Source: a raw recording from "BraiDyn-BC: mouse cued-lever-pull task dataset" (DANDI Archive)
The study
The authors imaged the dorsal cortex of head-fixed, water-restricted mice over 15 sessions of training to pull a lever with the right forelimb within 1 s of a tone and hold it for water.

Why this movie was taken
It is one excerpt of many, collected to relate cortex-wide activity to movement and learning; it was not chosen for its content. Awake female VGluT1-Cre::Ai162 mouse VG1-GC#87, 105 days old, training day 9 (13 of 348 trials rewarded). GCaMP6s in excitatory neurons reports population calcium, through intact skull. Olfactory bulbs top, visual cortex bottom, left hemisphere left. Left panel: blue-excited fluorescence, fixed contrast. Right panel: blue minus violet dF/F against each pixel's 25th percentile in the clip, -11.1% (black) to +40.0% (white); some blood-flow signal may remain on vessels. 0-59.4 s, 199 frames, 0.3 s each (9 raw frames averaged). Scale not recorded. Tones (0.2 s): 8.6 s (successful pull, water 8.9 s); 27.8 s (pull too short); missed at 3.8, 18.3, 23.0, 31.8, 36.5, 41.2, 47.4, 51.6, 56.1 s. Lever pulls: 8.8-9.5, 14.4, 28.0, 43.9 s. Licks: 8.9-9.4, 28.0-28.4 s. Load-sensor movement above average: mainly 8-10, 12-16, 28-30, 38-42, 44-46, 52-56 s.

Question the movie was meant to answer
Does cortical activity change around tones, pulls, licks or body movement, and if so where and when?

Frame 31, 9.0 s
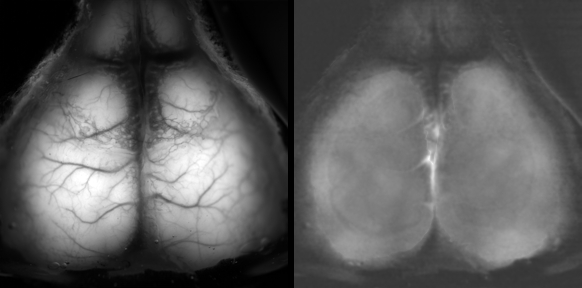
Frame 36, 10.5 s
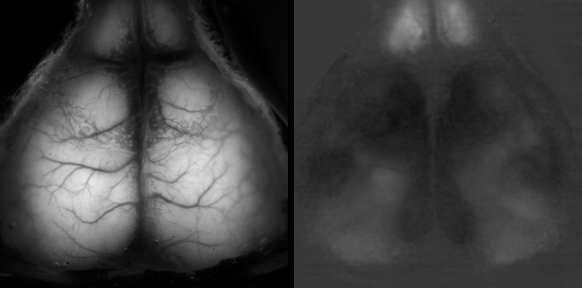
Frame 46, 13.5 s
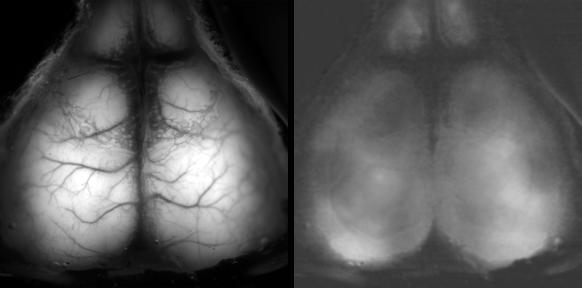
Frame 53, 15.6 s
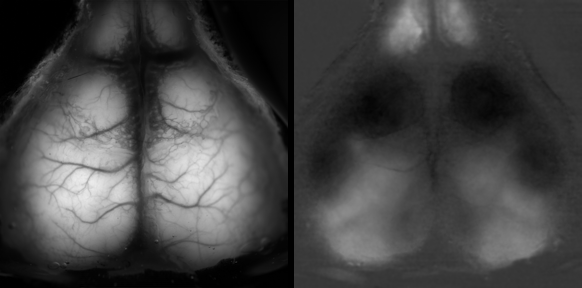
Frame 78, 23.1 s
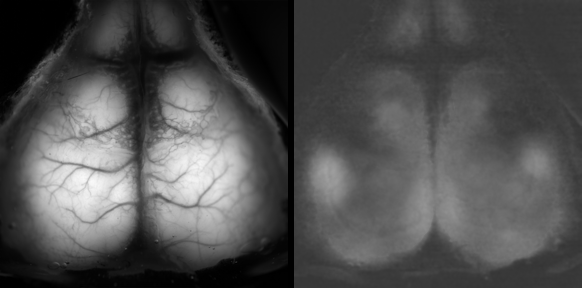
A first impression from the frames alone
Each strong sinus flash is followed by a bilateral trough about 1-3 s later. The frames and notes show the sinus flashing at 9.0, 28.2-28.8, 32.1 and 44.1 s, with bilateral cortical troughs at 11.7, 30.3, 33.3 and 45.6 s. The notes treat flash and trough separately. Established: venous pressure changes alter light-absorbing blood volume. Inference: one event (strain, breath-hold, startle or abrupt posture change) may briefly empty the sinus, and a refill or rebound could then be read as cortical silence, alone or with a real loss of drive. It would also explain why the 33.3 s trough needs no pull or lick. The link is not exclusive: the 43.2-43.5 s trough follows sustained movement before its flash, and the milder 35.4 s low has no flash close before it. Four pairs could be chance in a clip full of troughs.

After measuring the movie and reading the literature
Midline vein flash precedes cortical low, one mouse
In one mouse, four of four brief brightenings of the large midline brain vein were followed one to three seconds later by a cortex-wide low that is present in the calcium-sensitive light itself, but three other mice did not show the link and its cause is untested.

What cannot be settled comes first: there was no raw violet movie, reflectance, GFP control, breathing record or video, so the cause of the vein flash and of the later low is untested.

What is seen is sound for this clip. The midline vein brightens at 9.0, 28.2, 32.1 and 44.1 s, and after 4 of 4 the dorsal cortex falls low within 1.2-2.4 s. The mean low was not reached in 189 circular shifts, is deeper than after comparable activity peaks without a flash (p = 0.001), and survives adjustment for olfactory bulb and cortical level. A cruder count gives only p = 0.085, and tests were chosen after viewing.

The flash is largely a blood signal. In 31 of 31 flashes across five movies the corrected-to-blue ratio is below that of similarly dim tissue, using unclipped pixels; against the same pixels at other times it is below in about 25 of 31. It goes with licking: 27 of 33 flashes lie near a lick onset, about 8 expected, while 2 of 24 pulls without licks have one. Exceptions matter: two of the four flashes here have no detected lick. A similar loss of blood from large draining veins is published for locomotion.

The low is not explained by the inferred violet signal. It is in blue alone and for every violet weight tried. That speaks against venous refill misread as silence, but does not exclude an oxygenation effect, and the flash predicts the low beyond bulb activity in two of this mouse's three clips, which keeps a venous contribution open.

The link is neither exclusive nor general. Lows at 16.2, 43.5 and 55.8 s have no close preceding flash, the 43.5 s one coming just before a flash. In the same mouse 15 of 16 flashes over three days precede a low, chance about half; in three others 8 of 15, which is chance. The day-5 clip does not beat matched peaks (p = 0.34) and day 14 has two flashes. Licks themselves predict lows only in the main clip. Excluding the main clip, all movies pooled give p = 0.09.

I therefore hold, at about 55%, that one action empties the sinus and is separately followed by a fall in activity in this mouse. A chance pairing with ordinary undershoot (about 25%) and a vascular contribution (about 15%) remain. Averaging and display limits did not create the low, but a 60 s excerpt with four events could flatter it. The source text read does not describe it.

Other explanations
A. Sinus emptying and refill fake the low (first reader). For: timing; flash adds beyond bulb and activation in 2 of 3 clips of this mouse; inferred violet rises at flash then falls for 1-2 s. Against: low is in blue with violet recovered, independent of violet weight; the two other mice that flash repeatedly (4 and 11 times) show no such low. Wavelength-specific oxygenation effects untested. About 15%.
B. Ordinary post-activation undershoot or slow rhythm, met by chance. For: 4 events; 43.5, 16.2 and 55.8 s lows need no flash; day 5 does not beat matched peaks (-0.7, p = 0.34); other mice go the other way (+1.1, +1.7, p1 = 0.91, 0.92); all movies without the main clip p = 0.09. Against: main clip matched peaks p = 0.001. About 25%.
C. Subtraction over-correction. Against: present in blue alone. About 3%.
D. Movement. In-plane motion negligible; axial motion untested. About 2% for the low, possible contributor to the flash.

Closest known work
Nearest opened: PMC11931294 (word matches): locomotion in awake mice gives a fast early fall of total haemoglobin in veins draining to the sagittal sinus and in meningeal veins, before cortical blood rises. Same: brief behaviour-locked loss of blood from midline veins. Left as new: tie to licks rather than locomotion, and the later calcium low (one mouse).
PMC8285666 (opened at word matches): transient orofacial cortex suppression before delayed licking; regional, not after licking.
PMC7332290 (opened at word matches): lick-task wide-field imaging; no sinus flash in passages read.
PMC4181491 (not opened): most dural vessels constrict during locomotion.
PMC12119086 (not opened): haemodynamic occlusion in GFP mice, background.

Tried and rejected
Flash as calcium only: unlikely. White-limit clipping as cause of the low ratio: 47% of sinus pixels clipped on day 5, 0-11% elsewhere; ratio stays low in unclipped pixels (only 37 pixels on day 5). Low as violet artefact: not supported. In-plane motion: rejected. Flash marks any strong movement: rejected in main clip, 3 of 3 heavy movement periods lack one. General rule across mice: rejected. Bulb peaks as full explanation: all 10 precede lows in the main clip (0 of 189 shifts), but flash-free ones only p = 0.07, two movies show no bulb effect, and flash adds beyond bulb. Licks as cause of the low: not supported outside the main clip.
Display: up to 28% of cortical pixels hit the black limit (30.3 s), so corrected depth is underestimated there; blue unaffected. Nine-frame averaging limits order to 0.3 s. The 60 s baseline shifts absolute level, not the timing. A 60 s excerpt can produce a chance pairing with four events.

